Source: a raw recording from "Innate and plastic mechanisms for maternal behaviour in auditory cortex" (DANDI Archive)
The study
The authors image calcium in excitatory or inhibitory neurons of the auditory cortex of female mice while playing pure tones, recorded pup distress calls, or calls morphed to be faster or slower. They ask how much of the cortex's sensitivity to pup calls is innate and how experience with pups and oxytocin shape it.

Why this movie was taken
It is one of many recordings made before and after co-housing, not chosen for its content. Mouse NV63 (C57BL/6) was a virgin female co-housed with a mother and litter while slowed pup calls were played; she was imaged in vivo 24 h after first retrieving pups. Tempo-morphed calls (changed interval between syllables) were played during the recording, but sound times are not stored. The single grey panel shows a calcium indicator (type not recorded) in excitatory neurons; cells brighten as calcium rises with firing. The excerpt is raw frames 1181-1414 of 1620, 0 to 59.14 s, at about 3.9 frames per second. A 3-frame running mean (0.8 s) and light spatial smoothing blur brief events. Contrast is fixed; motion and bleaching are uncorrected; scale is not recorded; the view may be rotated or mirrored.

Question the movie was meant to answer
Do excitatory neurons change brightness during playback of morphed calls, and if so which ones and when?

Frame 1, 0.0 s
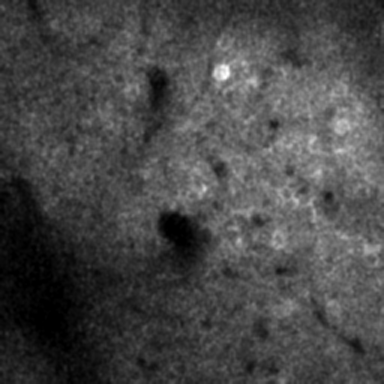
Excitatory neurons of this mouse's auditory cortex sit in a dense felt of dendrites and axons, and they load with indicator calcium whenever spikes open their voltage-gated calcium channels. Pumps and buffers then clear that calcium over hundreds of milliseconds or longer, so a burst normally appears as a fast rise and slower decay. Inputs from thalamus and neighbouring cortex carry sound timing, while local inhibition, known from other work to be reshaped by oxytocin and maternal experience, sharpens which call rhythms drive a cell. The experiment asks whether, after co-housing with slowed calls and a first retrieval, these neurons respond to altered syllable intervals.

At this moment most neurons look quiet or weakly active: several somata stand out only faintly, some as rings around a darker centre, probably a nucleus that excludes indicator. The neuropil carries a diffuse glow from many fine processes. One compact soma is far brighter than its neighbours, but a single frame cannot separate firing from high resting calcium or heavy indicator expression. Unlabelled blood vessels probably make the dark gaps: the broad shadow along one side suggests a large surface vessel, the deep round gap a penetrating one, and the small spots and streaks capillaries or unlabelled cells.

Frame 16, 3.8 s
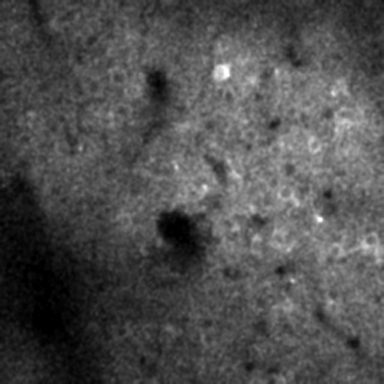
One excitatory neuron near the presumed penetrating vessel probably fires a short burst. Its soma, barely visible at first, lights up as a ring by 0.5 s, is brightest around 1.0–1.3 s, then fades gradually, with about a third of its rise still left at 3.8 s. That fast rise and slower fall fits spike-driven calcium entry followed by pumping and buffering. The nucleus stays darker, so the signal comes mainly from the cytoplasm. An adjacent ring-shaped neuron barely changes, so this activity is not shared by all neighbours. Without sound times, it could be call-evoked or spontaneous.

A tiny spot beside the vessel flashes at the peak, and another appears elsewhere at 3.8 s; these may be dendrite or axon segments. By 3.8 s several faint rings and the surrounding neuropil brighten together, by roughly 8% across the field, while unlabelled vessels keep their pattern. That fits a brief, widely shared rise in axonal and dendritic calcium better than a change of focus. The brightest soma holds steady, favouring high expression or resting calcium over a burst.

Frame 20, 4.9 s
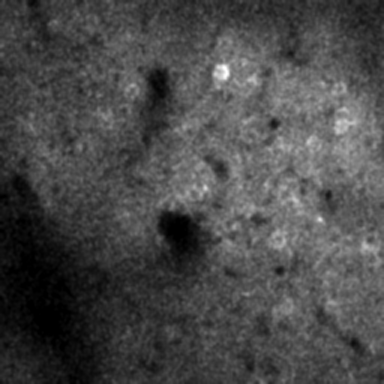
Many fine processes of the excitatory neurons probably share a brief calcium rise here, then clear it. The neuropil peaks at 4.1 s, about 9% above its usual level and higher in nearly every part of the field, and is back to that level by 4.9 s. In step with it, two ring-shaped somata at the field's edge, joined by a thin process that is probably a neurite, peak at 4.1 s and dim by 4.9 s. In visual cortex, neuropil signals pool many axons and dendrites and vary coherently over at least 200 µm (PMC5519560), so this may be synchronous input or local firing below what single somata show. Unlabelled vessels keep their pattern through the peak, so movement through the focal plane is a weaker explanation.

The tiny bright spot noted at 3.8 s stays in place, peaks around 4.1–4.4 s and is well down by 4.9 s, as calcium entering and clearing from a short piece of dendrite or axon would do. The brightest soma persists, again without a clear burst. A call, arousal or spontaneous network activity could each drive such a shared rise.

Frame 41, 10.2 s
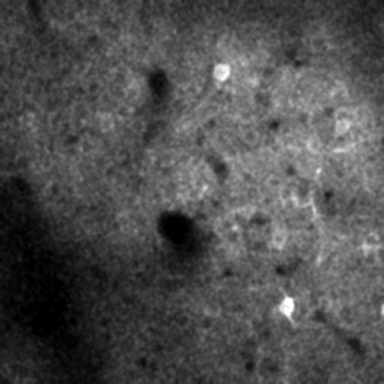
One excitatory neuron now fires what is probably a strong burst, the clearest activity so far. Its soma, a faint ring at 4.9 s, brightens modestly to a small peak at 8.2 s, is back near rest by 9.2 s, then flares by 10.2 s, filling the dark centre and revealing short processes at both poles. Nearby capillary gaps stay in place, so a focal shift alone is unlikely to explain such a rise. Calcium entering through voltage-gated channels as spikes invade the soma and proximal dendrites would do so.

A branched neurite farther off and a soma at the field's edge also brighten by 10.2 s, and the neuropil rises about 8% across the field, suggesting shared input, though most neighbouring somata stay dim. The neurite cannot be traced to the flaring cell. Earlier, a small soma near the penetrating vessel and a thin process light up at 5.6 s and fade by 6.7 s, and the tiny spot brightens again, but the vessels alter slightly at that moment, so focus may contribute. A spot touching the brightest soma flashes around 7.4–7.7 s, probably a dendrite or axon. Any link to calls remains untested.

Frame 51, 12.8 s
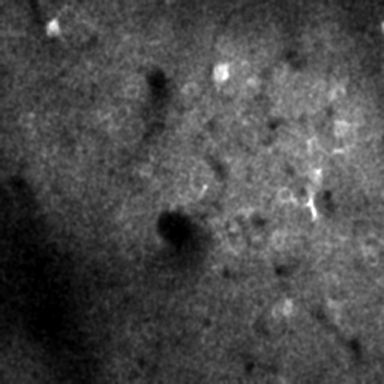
The excitatory neurons now fire at staggered times after the shared onset at 10.2 s. The soma that flared peaks around 10.5–10.8 s, still holds about half of its signal at 11.5–12.0 s and is faint by 12.8 s, as expected when spiking tapers off and pumps clear calcium. As it fades, a ring-shaped soma between the elongated vessel and the brightest soma lights up at 11.5–12.0 s and is nearly gone by 12.8 s. Another, far across the field, is barely visible at 12.3 s and bright at 12.8 s.

The branched neurite, probably a dendrite, peaks around 10.8 s together with the bright spot beyond it and a segment reaching the field's edge. All three dim by about 12.0 s, then brighten again by 12.5–12.8 s while the flared soma keeps fading. Pieces that rise and fall twice in step probably belong to one dendritic tree, and its cell is probably not the flared one. Back-propagating spikes or dendritic calcium entry could drive it. The overlap at 10.8 s fits input shared by two cells, and the tree's second rise shows that they need not fire together. Staggered firing could reflect different call preferences or spontaneous activity.

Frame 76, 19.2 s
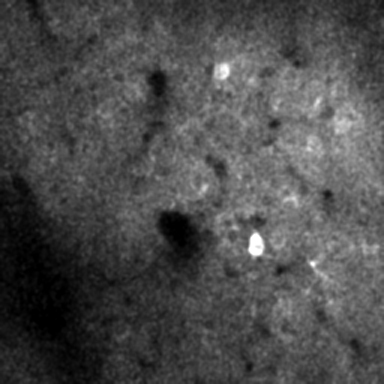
One excitatory neuron near the penetrating vessel now fires two separate episodes, the second much stronger. Its soma is indistinct at 12.8 s, a bright ring at 13.8 s and dim again by 14.8 s, while the ring-shaped neuron beside it stays visible, so lost focus is unlikely to explain the drop. The first episode was therefore probably a short burst, its calcium quickly cleared. The soma reappears faintly by 16.9 s, jumps by 17.7 s, holds level for almost a second, then climbs again to 19.2 s, as expected if a second volley of spikes arrives before pumps have cleared the first. Its dark centre nearly fills, probably because intense cytoplasmic signal above and below the nucleus spills in and the display saturates, though nuclear calcium could contribute.

The neighbour barely changes, so strong drive stays cell-specific. The branched neurite and the distant soma have dimmed sharply by 13.8 s. A tiny spot is bright at 17.2 s and fades, and another process lights up at 19.2 s. Repeated syllables could drive the recurring firing, but so could spontaneous bursting.

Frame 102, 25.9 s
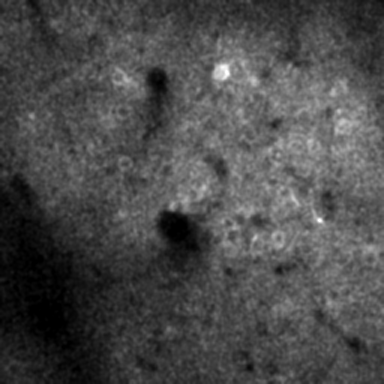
The excitatory neuron near the penetrating vessel ends its strong burst, then fires again more weakly. Its soma is still bright at 20.2 s, faint by 21.5 s, bright again at 22.5–22.8 s, and lost in the neuropil by 24.8 s; another rise is just starting at 25.9 s. A renewed rise during decay needs fresh calcium entry, so spiking probably paused and resumed. Its dark nucleus reappears as soon as the signal drops, which favours saturation and spill-in over nuclear calcium for the filled centre at 19.2 s. The ring-shaped neighbour never joins in, so the drive remains cell-specific.

Fine processes light up in turn: the one from 19.2 s dims by about 20.5 s and brightens again at 21.8 s, a spot near a capillary flashes at 21.5 s, and a bent neurite appears at 22.5 s and is gone by 23.6 s, probably brief dendritic or axonal calcium entry. By 25.9 s the spot that flashed at 3.8–5.6 s is bright again, now with a thin process leading to it. The vessels alter slightly at this moment, so focus could contribute. The bursts recur, but nothing here ties them to call syllables.

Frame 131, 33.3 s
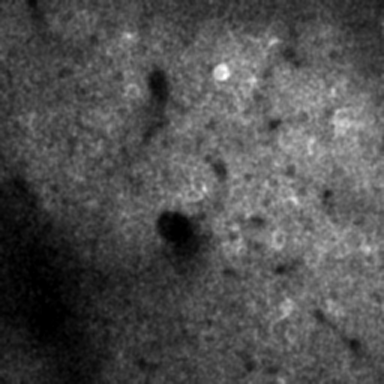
Groups of excitatory neurons and dendrites now brighten together, one group after another. The neuron near the penetrating vessel bursts again in two small steps, around 26.4 and 27.6 s, and is lost by 29.7 s, while its ring-shaped neighbour stays steady. Another ring, far from it, peaks at 28.2 s. At 29.2–29.4 s a ring-shaped soma beside the penetrating vessel, a soma near the field's edge with fine processes, and the branched neurite seen at 10.8 and 12.8 s light up at once, which suggests shared input to several cells.

A compact soma beside the brightest one peaks at 31.5 s. By 32.0 s a soma that was only a diffuse glow at 30.7 s saturates and shows short processes at both poles; it lies exactly where the cell flared at 10.2 s, so this is the same neuron firing again, this time without the branched neurite. The soma near the field's edge, dim at 30.7 s, is bright with it. Both are faint by 33.3 s, while nearby capillary gaps barely change, so brief spike-driven calcium entry and rapid clearance fit better than drift. Such overlaps could reflect call-evoked input or chance. At 33.3 s the whole neuropil is starting to brighten.

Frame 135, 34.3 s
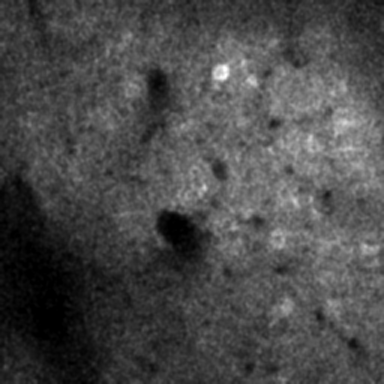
The tissue's axons and dendrites probably share their strongest calcium rise so far, although no excitatory soma fires a convincing burst. The neuropil is about 9% above its usual level at 33.3 s, peaks 13% above it at 33.5 s and is nearly back by 34.3 s. Every part of the field takes part, with gains of roughly 10–20%, and several short processes, including ones near the brightest soma, stand out at the peak and fade with it. Unlabelled vessels keep their pattern, and the brightest soma gains only about 4%, so neither a depth shift nor a change in illumination explains the rise well.

In visual cortex, neuropil signals pool the activity of many axons and dendrites and vary coherently over at least 200 µm (PMC5519560). A synchronous volley of input, or many weak local spikes, would therefore look like this. A long, thin neurite shows at 33.8–34.1 s and is lost by 34.3 s, probably a brief calcium signal in one axon or dendrite. The shared rise is the kind of signal a call could evoke, but movement-related arousal or spontaneous network activity would do the same, and sound times are missing.

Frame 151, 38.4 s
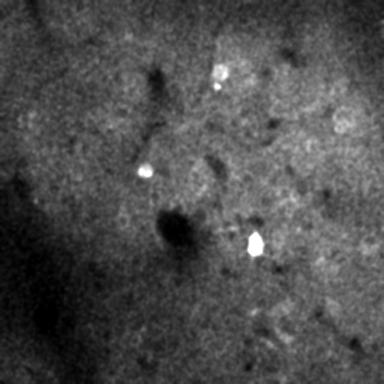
The excitatory neuron near the penetrating vessel probably fires its strongest burst so far, building in two steps. Its soma is indistinct at 35.1 s, a thin ring at 35.6 s and a bright ring by 36.1 s. It then sags slightly until about 37.1 s, probably because spiking eases and pumps gain ground, before rising to saturation by 38.4 s as a new volley of spikes adds calcium. Its dark nucleus disappears only at that last step, again fitting saturation and spill-in. The ring-shaped neighbour does not brighten. The vessels alter slightly around 35.3 s and again from about 38.1 s, but they look normal in between while the soma stays bright, so focal drift cannot explain the burst.

Also by 38.4 s, a compact two-lobed structure beyond the elongated vessel and the small spot beside the brightest soma, which also flashed near 7.5 s, light up. They may be small somata or dendrites in cross-section, and the simultaneous small shift makes their sudden appearance less certain. Shared drive, call-evoked or linked to movement, or chance could explain the coincidence. Earlier, the branched neurite lights up weakly around 35.1 s and fades by 36.1 s.

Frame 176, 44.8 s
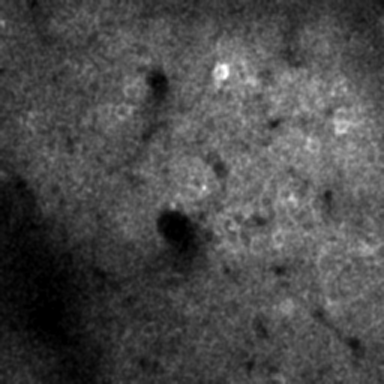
The excitatory neuron near the penetrating vessel fires in two more waves, then clears its calcium. Its soma stays saturated until about 39.9 s, dips clearly at 40.7–41.0 s and brightens again to a second peak near 41.7 s, so spiking probably eased for about a second and then resumed. The signal falls from 42.5 s, the dark nucleus is plain again by 43.8 s, and by 44.8 s only a faint outline remains. That outline and the still-visible ring-shaped neighbour show that the cell did not simply leave focus: entry has stopped and pumps have caught up.

The two-lobed structure is saturated at 38.7–38.9 s, about half as bright above its surroundings by 40.5 s and essentially gone by 42.8 s. Because it goes on fading smoothly after the small shift in the vessels has passed by 39.4 s, most of its signal is probably calcium. The spot beside the brightest soma falls faster and is weak by 40.2 s; if it is a thin process, its high surface-to-volume ratio would speed clearance, but briefer drive would also do this. Neither structure joins the neuron's second wave strongly, so at most they shared its first drive, evoked by calls or not.

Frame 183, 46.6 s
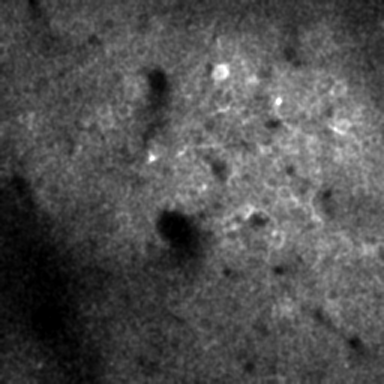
Several fine dendrites or axons probably take up calcium nearly together at the end of this interval, as part of a rise shared by the whole neuropil. The neuropil is at its usual level until about 45.8 s, about 5% above it at 46.1 s and 9% above at 46.6 s, with its strongest gain in the middle of the field. A compact spot near a capillary, partly lit at 46.1 s, is close to saturation by 46.3 s. By 46.6 s a second lights up beside the elongated vessel's lower end, and a curved neurite arching over the gap near the penetrating vessel brightens strongly. Unlabelled vessels keep their pattern throughout, so these processes did not simply move into focus. Back-propagating spikes or synaptic channels could admit the calcium.

No soma fires a clear burst with them, though one near the large surface vessel brightens weakly around 46.1 s. Activity spread over many processes but few somata could reflect incoming axons and subthreshold or dendritic responses to shared input, from a call, from movement-related arousal or from spontaneous network activity.

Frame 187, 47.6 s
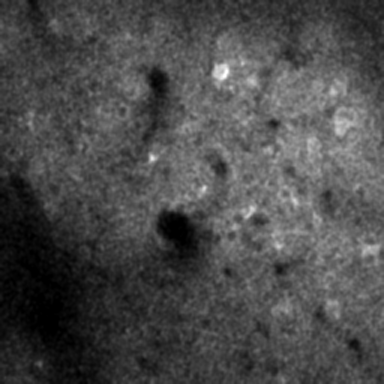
The cluster of active dendrites or axons now goes quiet as calcium entry stops and pumps clear it. The compact spot near the capillary is still bright at 46.8 s, weakening at 47.1 s and almost gone by 47.4 s. The spot at the elongated vessel's lower end and the curved neurite near the penetrating vessel instead peak around 47.1 s, and both are clearly dimmer by 47.6 s. The branched neurite seen in earlier episodes joins weakly, peaking around 46.8 s. These signals therefore overlap but are spread over about half a second, which fits several processes with their own timing inside one shared event better than a single cell filling at once.

The neuropil follows the same course, from about 9% above its usual level at 46.6–46.8 s to 3% at 47.6 s, while unlabelled vessels keep their pattern, so the fading is real clearance and not a return to another depth. A ring-shaped soma near the field's edge becomes easier to see as the process crossing it dims, which is poor evidence of firing. No neuron shows a clear somatic burst or a response that can be tied to a call.

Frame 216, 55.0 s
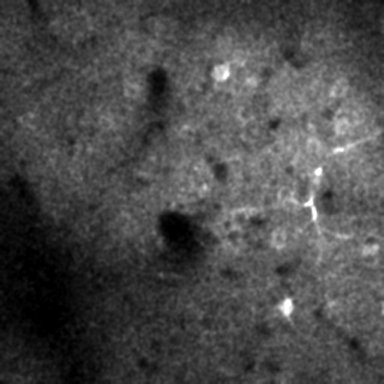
Excitatory neurons fire one after another, and then a soma and a branching dendrite flare together. A soma near the large surface vessel turns on abruptly at 48.9 s, saturates at 49.2–49.4 s, has lost about half its signal by 50.2 s, when its dark nucleus shows again, and is near rest by 52.5 s, as expected after a single burst. Far across the field, the neuron that flared at 10.2 and 32.0 s then fires twice: it peaks at 53.5 s, sinks by 54.3 s and rises again to 55.0 s.

The second rise coincides with a branched neurite, with thin side branches, a bright spot and a segment reaching the field's edge, lighting up between 54.5 and 55.0 s. These are the pieces that lit up together at 10.8 and 12.8 s, so they are probably one dendritic tree whose soma lies outside the plane, filled by back-propagating spikes or a local dendritic spike. Nearby vessels stay in place. Tree and soma also flared together at 10.8 s, but the soma fired alone at 32.0 and 53.5 s and the tree without it at 12.8 and 29.2 s. They are therefore probably separate cells that sometimes share input, call-evoked or not.

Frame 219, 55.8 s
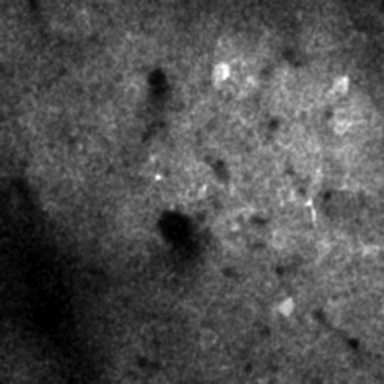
The branching dendrite and the soma that flared at 55.0 s both lose calcium signal, as expected once spiking slows and pumps overtake entry. The tree's pieces decline nearly together: the segment reaching the field's edge and the thick branch point keep about a third of their rise at 55.8 s, and the bright spot about half. Fading in step, as they rose in step, supports a single dendritic tree. The flared soma dims steadily from 55.3 s and is about half spent by 55.8 s, so its burst did not continue long past 55.0 s.

Meanwhile the whole neuropil brightens, reaching about 10% above its usual level at 55.8 s in every part of the field while unlabelled vessels keep their pattern. That fits another shared rise in axonal and dendritic calcium. At its peak another neuron, a faint ring near the field's edge, brightens abruptly while the ring-shaped neuron next to it changes little, suggesting a new burst. A tiny spot near the penetrating vessel also appears. Shared input may have brought this cell to threshold, but nothing links it demonstrably to calls.

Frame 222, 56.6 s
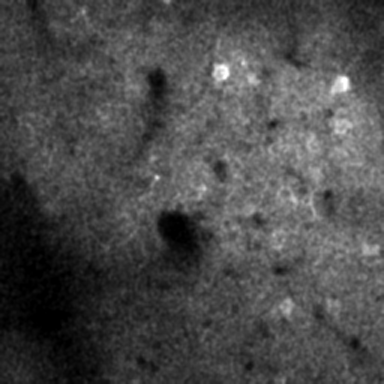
The excitatory neuron near the field's edge carries its new burst to saturation, confirming the rise first seen at 55.8 s. Its soma brightens through 56.1 s, fills and peaks at 56.3 s and is still bright at 56.6 s, while the ring-shaped neuron beside it barely changes, so calcium entry outpaced clearance in this cell specifically. It is probably the cell that lit up more weakly as a ring at 28.2 s. A faint, thin process running outward from it at 56.1–56.3 s may be its dendrite, filled by back-propagating spikes, but it is lost by 56.6 s.

The branching dendrite keeps clearing, its branch point fading to a thin outline, and the soma that flared at 55.0 s dims to about a fifth of its peak signal. The tiny spot near the penetrating vessel holds until 56.3 s, then weakens. The shared neuropil signal also falls almost to its usual level by 56.6 s, with unlabelled vessels unchanged, so the dimming reflects calcium clearance and not drift. The neuron's burst outlasts the shared rise that it began with, so its own spiking probably sustained it, call-evoked or not.

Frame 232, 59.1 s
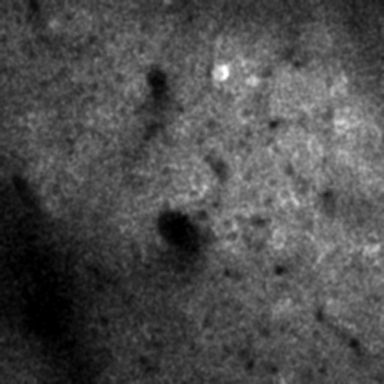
The excitatory neuron near the field's edge stops its burst and clears its calcium quickly. Its soma, saturated at 56.3 s, is clearly dimmer by 57.1 s and only a faint ring by 57.9 s, while the ring-shaped neuron beside it persists, so pumps overtaking entry explain the drop better than lost focus. The soma that flared at 55.0 s is back near its resting level, and the last thin outline of the branching dendrite gone, by about 57.3 s.

No new soma fires a clear burst, but the whole neuropil brightens once more, to about 11% above its usual level at 58.4 s, with every part of the field taking part and vessels holding their pattern: another shared calcium rise. The distant soma that fired at 12.8 s brightens weakly just afterwards, from about 58.6 s. A tiny spot beside a capillary gap appears at 57.3 s, peaks around 57.6–57.9 s and is nearly gone by 59.1 s; another, farther off, shows at 58.4–58.6 s. These are probably brief calcium signals in dendrites or axons.

Across the excerpt, individual neurons burst mostly in turn, some repeatedly, between brief neuropil rises shared by the field, while the brightest soma stays steady. Without sound times, none can be called call-responsive.

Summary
Excitatory neurons convert spikes into calcium signals: voltage-gated channels admit calcium, then pumps and buffers clear it. Here somata burst mostly in turn, brightening within about a second and usually fading over one to three. The cell near the presumed penetrating vessel is most active, with episodes peaking around 1.0, 13.8, 19.2, 22.8, 26.4 and 27.6 s, then a long burst from about 35.6 to 44 s with separate waves. Its ring-shaped neighbour barely changes. Another soma flares at 8.2, 10.5, 32.0, 53.5 and 55.0 s; others fire once or twice, at 12.0, 12.8, 28.2, 29.4, 31.5, 49.3 and 56.3 s. One branched dendritic tree lights up repeatedly, strongly at 10.8, 12.8 and 55.0 s and weakly around 29.2, 35.1 and 46.8 s. The whole neuropil also rises briefly by about 9–13% near 4.1, 10.2, 33.5, 46.8, 55.8 and 58.4 s, which suggests shared input. The brightest soma stays steady. Small tissue shifts, near 5.6, 13.3, 25.9, 35.3 and 38.7 s, make faint changes then less certain.

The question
The movie answers it partly. Some excitatory neurons do brighten during the recording: the cell near the penetrating vessel (19.2, 38.4 s), the soma flaring at 10.5, 32.0, 53.5 and 55.0 s, and those at 12.8, 49.3 and 56.3 s. Neighbouring cells stayed steady, and vessels mostly stayed put, favouring real calcium entry. At 33.5 and 58.4 s, by contrast, the neuropil brightens across the field while no soma clearly bursts. Whether any rise was evoked by a call, or by one syllable interval more than another, cannot be judged: sound times are missing and the averaging blurs timing. This excerpt alone cannot test effects of co-housing or oxytocin.

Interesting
1. The neuron near the penetrating vessel bursts repeatedly beside a steady neighbour, and the same cell also bursts in another recording of this field under the same condition. It could be tuned to particular call rhythms or intrinsically excitable. Some bursts (13.8, 26.4, 35.6 s) begin near small tissue shifts, so movement-related drive is also possible. I am fairly sure of the bursts, not the cause. Aligning its trace to sound onsets, silent periods and body movement, with cell-attached recording, would test this.

2. A branched dendritic tree without a visible soma flares with a distant soma at 10.8 and 55.0 s, yet each also fires without the other. They are probably separate cells that sometimes share input, though two coincidences could be chance. The tree's calcium could come from back-propagating or local dendritic spikes. Fast volumetric imaging of sparsely labelled cells would separate these.

3. The neuropil rises together across the field for about a second. In visual cortex such signals pool many axons and dendrites (PMC5519560), so these may be synchronous inputs: calls, arousal or spontaneous activity. I am fairly sure the rises are real, because vessels keep their pattern and the brightest soma barely follows. Sound times and facial or running video would identify their cause.

4. The brightest soma never clearly bursts and has no clear dark nucleus. If the indicator is of the GCaMP type, a filled nucleus can accompany high expression and weak responses (PMC9699699). Its steadiness is clear; its cause is a guess. Lifetime imaging, or a second, calcium-insensitive fluorophore, would help.

